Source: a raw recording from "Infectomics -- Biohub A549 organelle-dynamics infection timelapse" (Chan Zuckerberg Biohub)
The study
Live human A549 lung adenocarcinoma cells carrying fluorescent reporters were filmed on Mantis, a combined label-free and light-sheet microscope, in three conditions: uninfected (no virus or vehicle), dengue virus at MOI 5 and Zika virus at MOI 5. Each condition has one well of 81 fields; the collection records cell and organelle dynamics during infection.

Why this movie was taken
It is one field of the uninfected control well, B2, and was not chosen for what it shows. Left panel: fluorescence, green = CAAX-mScarlet (plasma membrane), magenta = H2B-IFP (nucleus). Right panel: label-free phase of the same field, one plane. No channel reports infection. 0.260 µm per pixel; 11 frames, 120 min apart, from 5 h to 25 h after the other wells were infected (taking the archive's 'hours post perturbation' as the first frame). Fluorescence is a projection that may not span the whole cell depth, shown with gamma 0.7 and fixed contrast; the brightest parts can saturate. Bleaching, drift and focus are uncorrected. Fields of one well can overlap, so they are not independent replicates.

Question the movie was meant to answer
How do the shape, position, number, membrane and nuclei of uninfected cells behave over these 20 h, as a reference for the infected wells?

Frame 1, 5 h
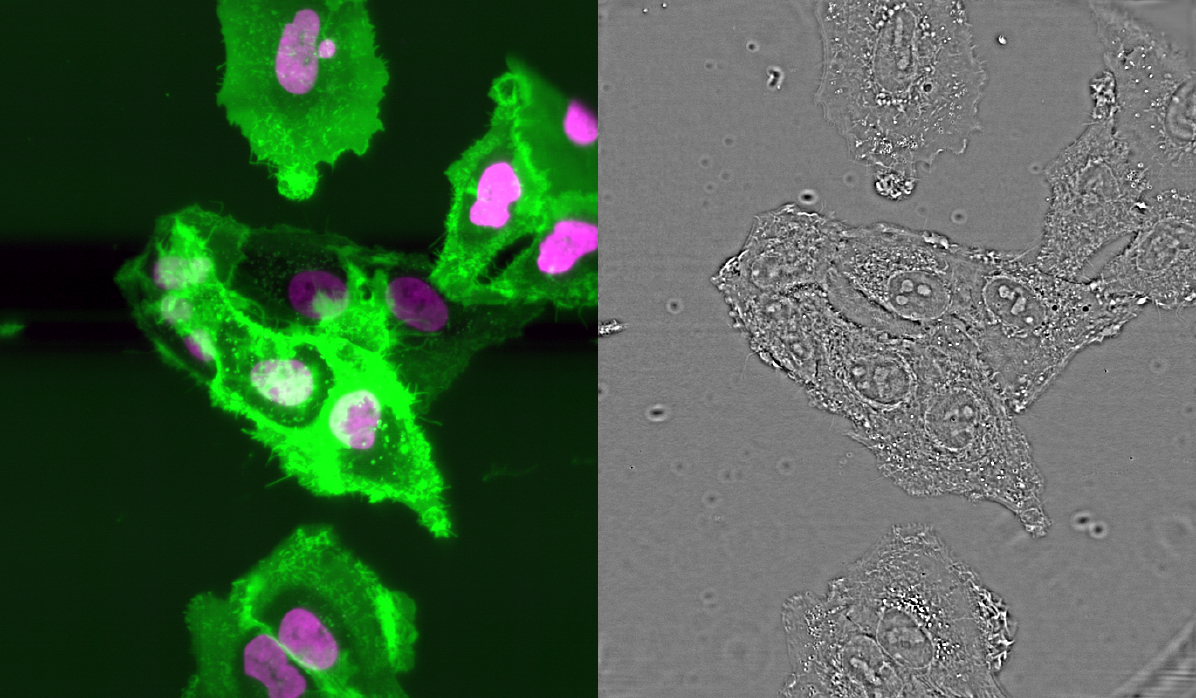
These are uninfected A549 cells, a lung adenocarcinoma line that spreads flat, crawls, divides and forms loose epithelial islands. CAAX-mScarlet is held by a lipid anchor on the inner face of the plasma membrane and on some internal vesicles, so it reports cell edges, protrusions and membrane traffic. H2B-IFP is built into nucleosomes and reports chromatin, while phase adds nucleoli and refractile granules. The control asks how far 20 h of ordinary crawling, growth and division alone change cells that dengue or Zika might also alter.

At 5 h the cells are attached and in interphase: phase shows nucleoli in several nuclei and none has condensed mitotic chromosomes. A central island of closely apposed cells lies among smaller groups, with bare substrate left for migration. Fine filopodia or retraction fibres fringe the free edges, and the upper cell ends in a membrane-rich knob, either a ruffle or a retracting tail. Several nuclei are irregular without any virus. The upper cell carries a small H2B body about 5 µm across beside its nucleus, probably a micronucleus; a neighbouring group has a lobed nucleus; and at the island's pointed end one dim cell's nucleus is lobed while H2B below it forms two separate bodies about 11 µm apart, either two nuclei or one pinched nearly in half. The lower pair, with membrane between their nuclei, could be sisters. Reporter levels differ strongly between cells, probably from uneven expression, although a shadow band dims the central ones.

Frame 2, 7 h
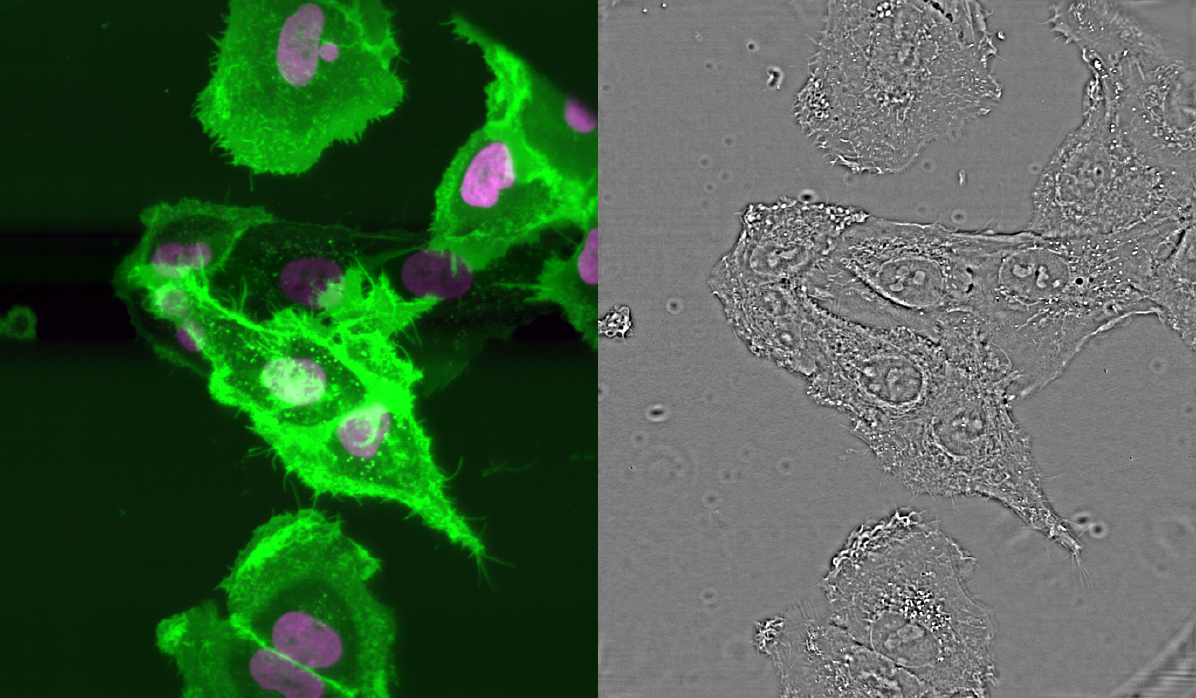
Over these two hours the cells stay in interphase and rework their edges, each redirecting its protrusions while holding its neighbours. The upper cell has drawn its knob into a broad, rounded margin bearing short filopodia. This fits a transient tail or ruffle being resorbed, and its nucleus and small H2B body have barely moved. In the lower pair, ruffling has shifted from one flank to the edge facing the island, probably because Rac- and Arp2/3-driven actin assembly moved there; the membrane between their nuclei persists.

The strongly labelled island cells send finger-edged sheets across their dim neighbours, while the outer one stretches into a tapered, fibre-tipped process that could be a new front or a tail. The upper-right cell spreads a lamella over an adjacent cell, and its nucleus becomes smoother, with one notch left, at an unchanged area of about 165 µm². The earlier lobing was therefore at least partly reversible. H2B dims by roughly a third in nearly every nucleus, so this reflects bleaching or imaging and not a change in that cell. At the island's pointed end, the two separate H2B bodies now lie closer and are joined by a thin H2B neck, which fits one strongly constricted nucleus, or a chromatin bridge between two. No cell visibly divides or dies.

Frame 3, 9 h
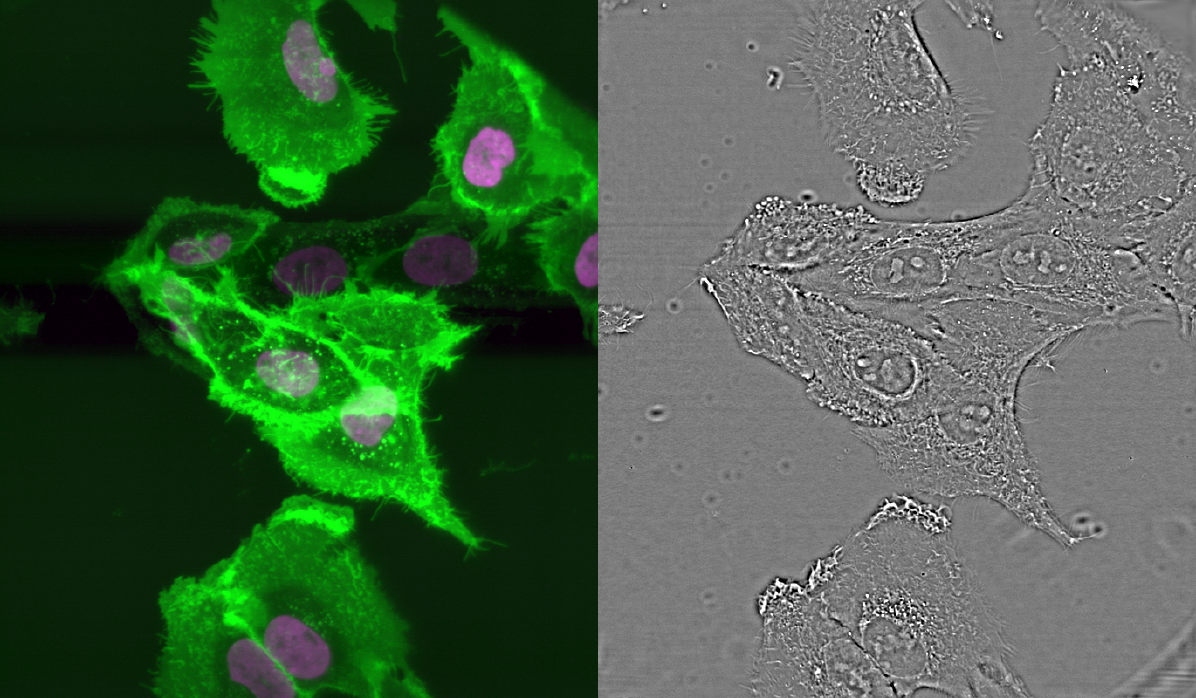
Still in interphase, the cells now gain edge in one place and lose it in another. The upper cell polarises: its margin facing the island lifts into a membrane-rich, cup-like ruffle, while the opposite flank pulls in to a concave edge next to the nucleus and the side between carries long filopodia or retraction fibres. Actin assembly probably drives the ruffle and myosin contraction the retraction; the cup could also be a macropinocytic ruffle, but no uptake is visible. Its small H2B body now overlaps the nucleus in projection, yet remains a sharp disc brighter than the chromatin around it, so the two have not visibly merged.

The strongly labelled island cells consolidate their fingered sheets into a broader lamella over the dim neighbour, whose own free margin withdraws. The outer cell's tapered process keeps its tip almost in place, which favours an adherent tail over a new front. The upper-right cell withdraws the lamella noted at 7 h, leaving trailing fibres, and its nuclear notch deepens, so that smoothing was temporary. In the pinched nucleus at the island's pointed end, the neck between the two lobes widens, as if the constriction were relaxing. No cell visibly divides or dies.

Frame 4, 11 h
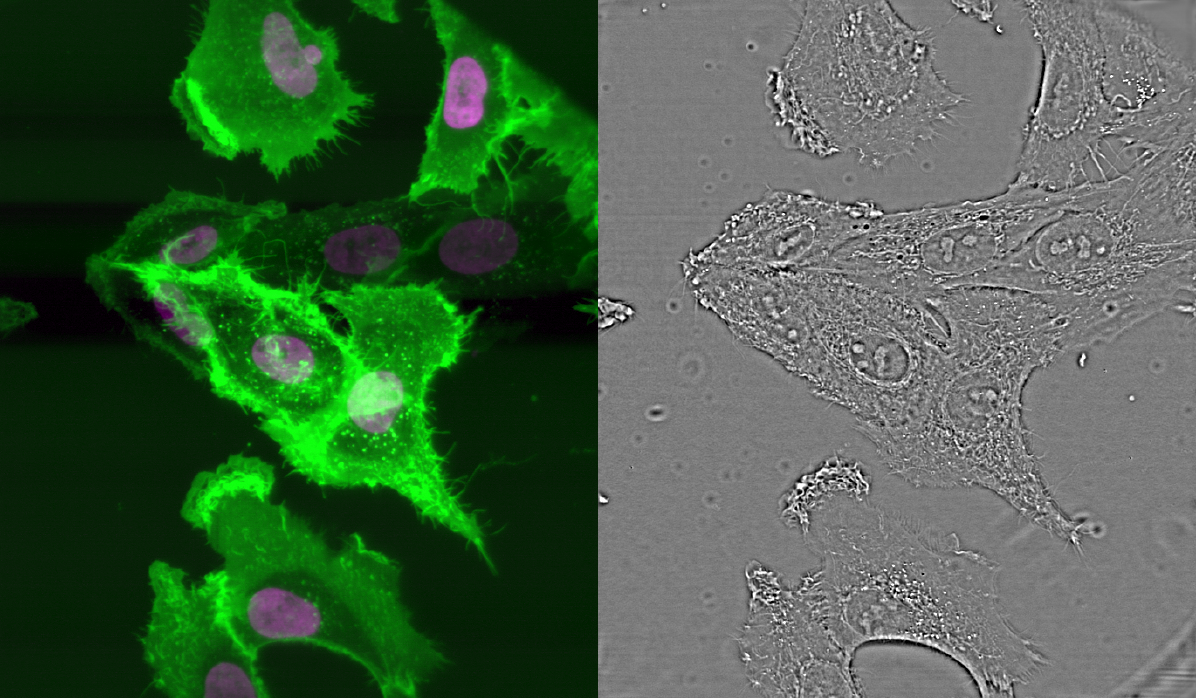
The uninfected cells are still crawling, now loosening some contacts without breaking up the island. In the lower pair, the nuclei move apart and a smooth, concave gap of bare substrate opens between the cell bodies. The cells stay joined near their fronts, and the upper one pushes a ruffled lamella toward the island. Actin-driven traction at that front, with myosin-driven contraction along the arc-shaped margin, probably pulls the pair apart.

In the island, two dim cells' nuclei shift 11 to 15 µm away from the pointed end while the strongly labelled nuclei move less than 5 µm, so neighbours slide past one another. At that pointed end, the two H2B lobes now form one broad nucleus with a deep notch, so a near-bisecting constriction has relaxed within six hours; fusion of two overlapping nuclei is less likely. A slit opens between the two strongly labelled cells, yet the sheet edge crossing the outer nucleus now covers more of it, suggesting greater overlap there.

The upper cell moves its ruffle to another flank and withdraws its island-facing margin. Its small H2B body again lies at the nuclear margin. The upper-right cell narrows, and its nucleus elongates and smooths again. No division or death is visible.

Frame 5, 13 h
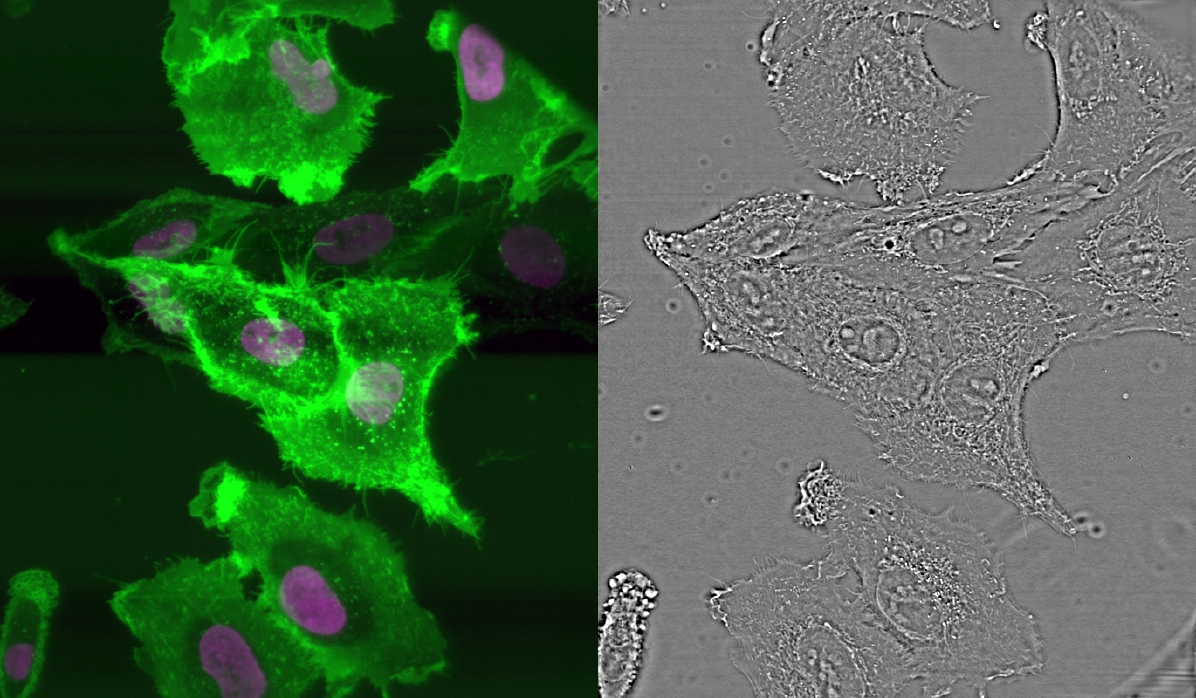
The island is now being stretched as its cells pull in opposite directions. At the pointed end, two dim cells and their nuclei advance outward, while the farther of the other two dim cells moves the opposite way, widening the space between that pair's nuclei. Traction at opposing fronts probably drives this, with contacts letting cells slide without breaking. The strongly labelled cells close their slit along a continuous membrane seam, so the 11 h gap was brief, and send long filopodia over a dim neighbour. The tapered process loses its long tip fibre, consistent with a slowly retracting tail.

The lower pair also refills its gap: the cell bodies spread together although their nuclei stay well apart, so that separation was not a commitment to part. The upper cell replaces its flank ruffle with one facing the island, and its small H2B body overlaps the nucleus again. A narrow cell with a granular, refractile end enters near the lower pair. No cell visibly divides or dies.

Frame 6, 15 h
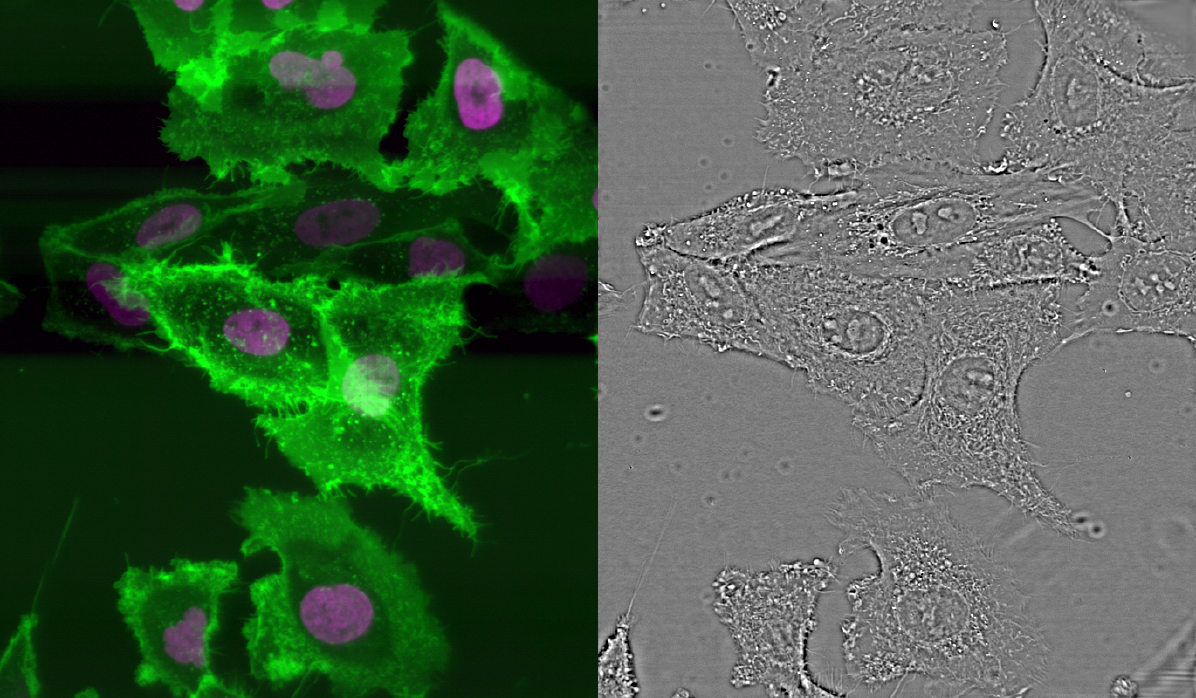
The uninfected cells are repacking the field, closing some free space while the lower pair comes apart. Bare substrate now separates the two cell bodies within view, so the 13 h refilling was temporary. Where the partner cell lay there is now a compact, granular cell whose multi-lobed nucleus covers about 124 µm², against about 236 µm² before, and holds no more than about 60% of its H2B. That fits a daughter soon after an unseen mitosis, its sister lying out of view, better than contraction alone, which should not remove H2B; a different cell having moved in is also possible. The larger cell spreads a fringed lamella, and its H2B total is unchanged.

Beside the strongly labelled cells, a dim spindle-shaped cell with its own nucleus now lies where no nucleus was visible at 13 h. The neighbouring dim cell, whose nucleoli had blurred by 13 h, may have divided between frames: the new nucleus is about 0.6 of that one's area. The cell could instead have crawled in, and no mitotic stage was captured to decide.

The upper cell converts its compact ruffle into a broad front meeting the island, and the upper-right cell extends spiky protrusions from its formerly smooth flank. At the island's pointed end, a dim cell advances and blunts the tip. The strongly labelled pair keeps its seam but shortens its long filopodia. No death is evident.

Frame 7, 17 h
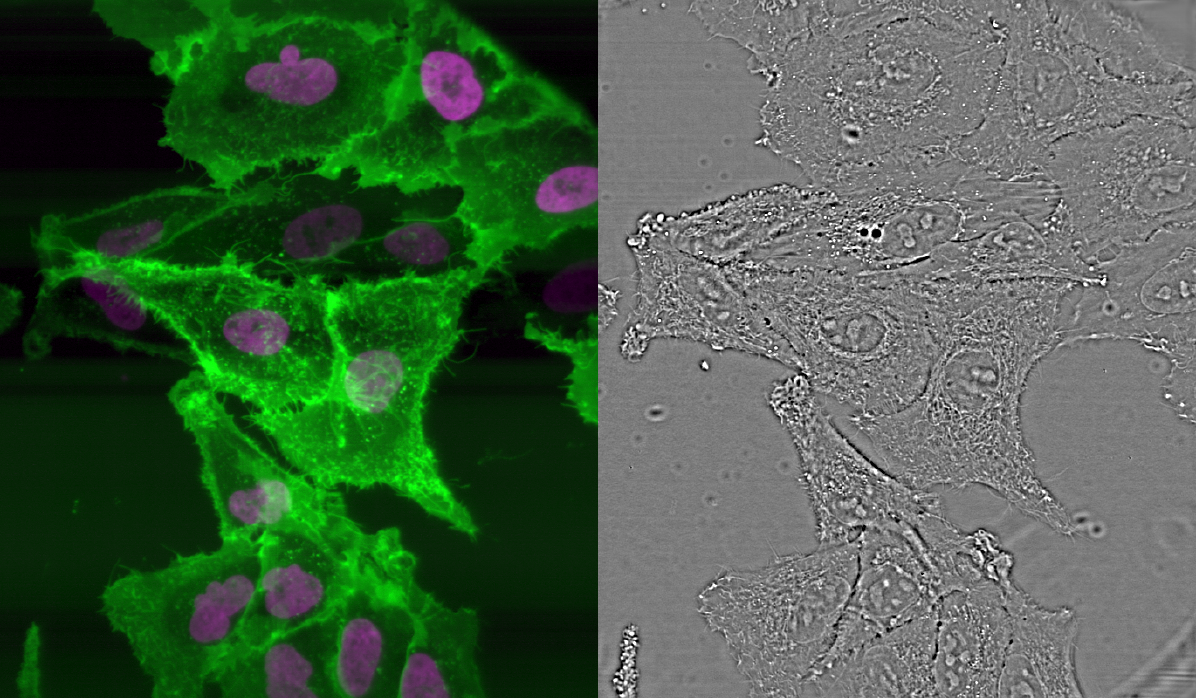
The uninfected cells are crowding into a more continuous sheet, by migration and very probably by division. The lower space now holds six nuclei where two stood at 15 h, and one round of division by both cells would give only four, so at least two must have come from outside the view. The large, H2B-rich nucleus of 15 h is gone. Two lobed, smaller nuclei with equal H2B, each about 0.6 of its total, flank a border that phase shows as a dark cleft, as expected if that cell completed mitosis between frames. Lobing is common when the envelope has just re-formed around chromatin. The identities of the original pair are lost. The lower cells abut along shared membrane borders, and their leading cell reaches the strongly labelled pair with a ruffled, granular tip in phase. That pair barely moves: nuclei, seam and tapered tail stay in place.

The upper cell and its right-hand neighbour close the gap between them along a new border, probably through contact between their lamellae and cadherin adhesion. Another nucleus moves into view beside them. At the island's pointed end, the dim cells retract into knobbly, refractile tips while a strongly labelled sheet extends over them. The small H2B body now protrudes from the upper nucleus like a bud, though attachment is uncertain in projection. No mitotic figure or death is visible.

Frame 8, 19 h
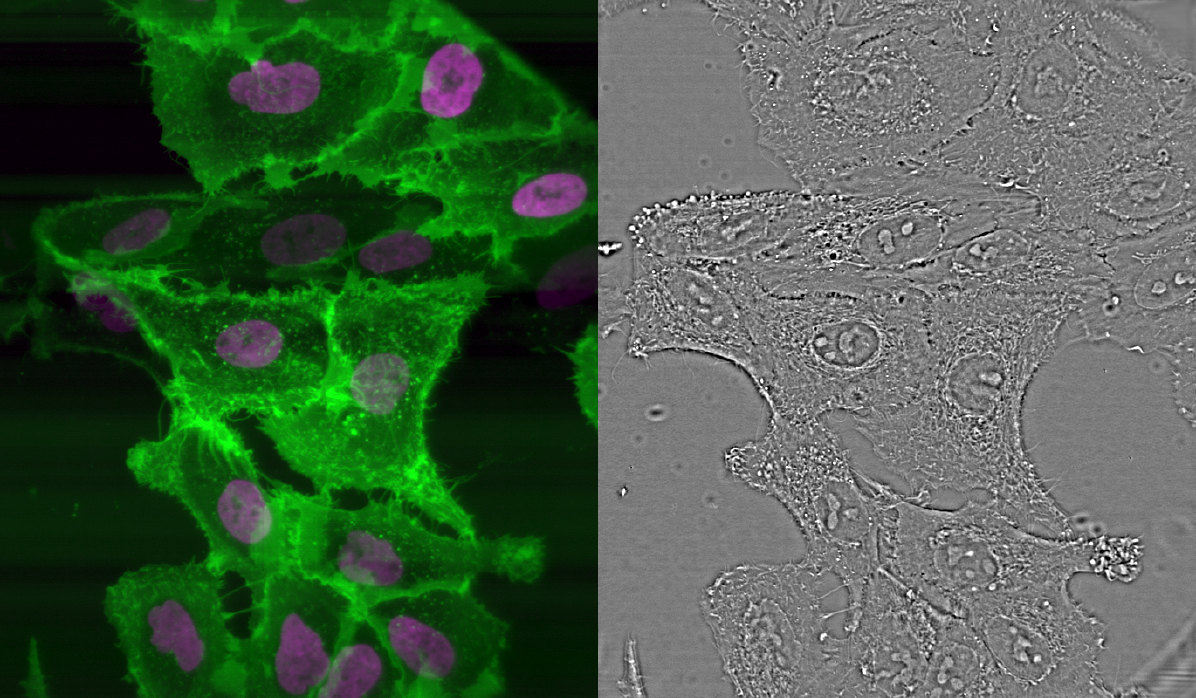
The lower newcomers and the island now link into one sheet, enclosing small patches of bare substrate. The leading newcomer meets the strongly labelled pair along a CAAX-rich, folded edge with fibres crossing it, suggesting overlapping, ruffled membranes and perhaps new adhesions. Its nucleus, indented at 17 h, is now smoother, oval and larger (about 140 to 178 µm²), so that distortion was at least partly reversible. A second newcomer reaches the tip of the anchored tail, and its far end bears a granular ruffle facing free space. Its nucleus is lobed.

Six nuclei remain in the lower group, so this change needs only rearrangement. As the lower cells spread apart, a slit crossed by thin strands opens between them, probably from traction and stretched adhesions; the leading newcomer's own nucleus hardly moves.

At the island's pointed end, the dim cells replace their knobbly tips with broader margins while the strongly labelled sheet draws back. Smooth concave edges between contacts suggest contractile actin arcs. In the upper cell, chromatin has become patchier and nucleoli are hard to make out in phase, which may mean it is nearing mitosis, while the small H2B body sits flattened against the nucleus. No mitosis or death is visible.

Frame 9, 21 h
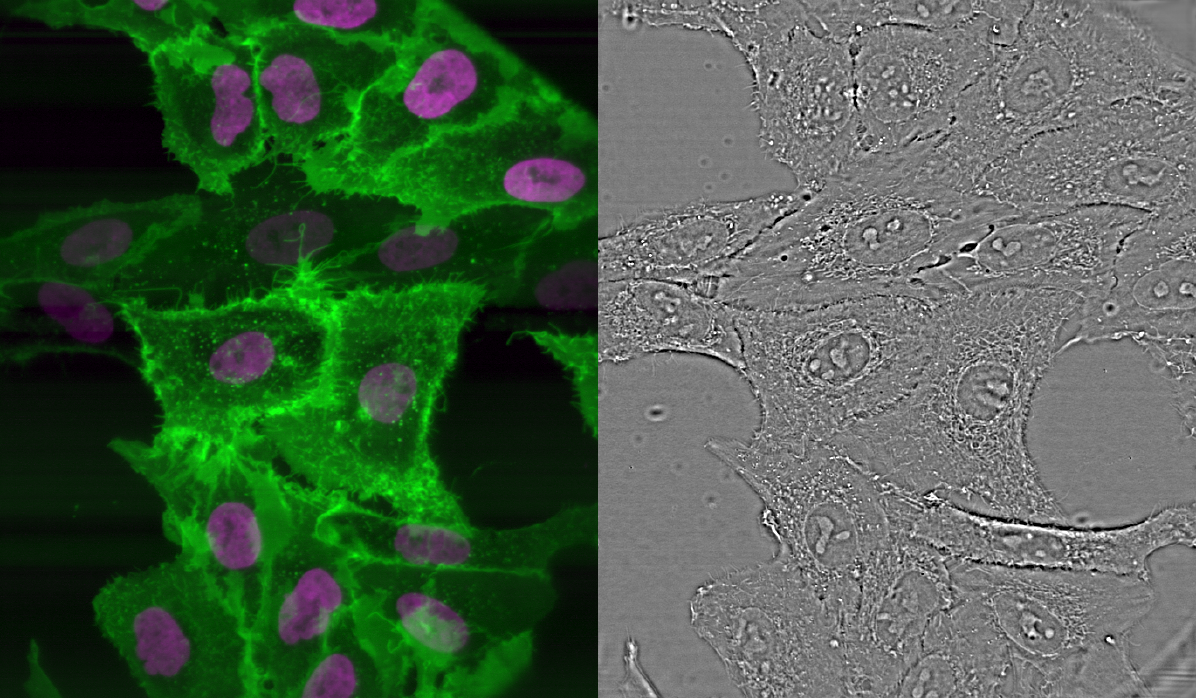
The upper cell has probably divided, the clearest case in this field. Where it held one large nucleus at 19 h, two smaller nuclei of about 200 and 173 µm² lie side by side in much the same territory, separated by a new CAAX-lined border. Phase shows that border as a narrow cleft with a bright spot midway, possibly a midbody, and several small nucleoli in each nucleus, as in early G1. Mitosis, cytokinesis and respreading would then fit within two hours, although no mitotic stage was caught. One caution is that the two nuclei together hold about 1.5 times the earlier H2B signal, more than a simple halving predicts, so a neighbour moving in is not excluded. One nucleus is bent and the other notched, as can happen when the envelope re-forms around chromatin. The small H2B body is no longer distinct; it may have joined a daughter nucleus, and only a faint H2B speck lies in the cleft.

The lower group keeps six nuclei. The second newcomer has probably become the refractile spindle cell, its granular ruffle giving way to a long process as its nucleus moves outward. Behind the leading newcomer the slit nearly closes, so that opening was temporary. The strongly labelled pair sends a tuft of filopodia from its seam over a dim nucleus, while the dim cells stretch beyond view. No death is visible.

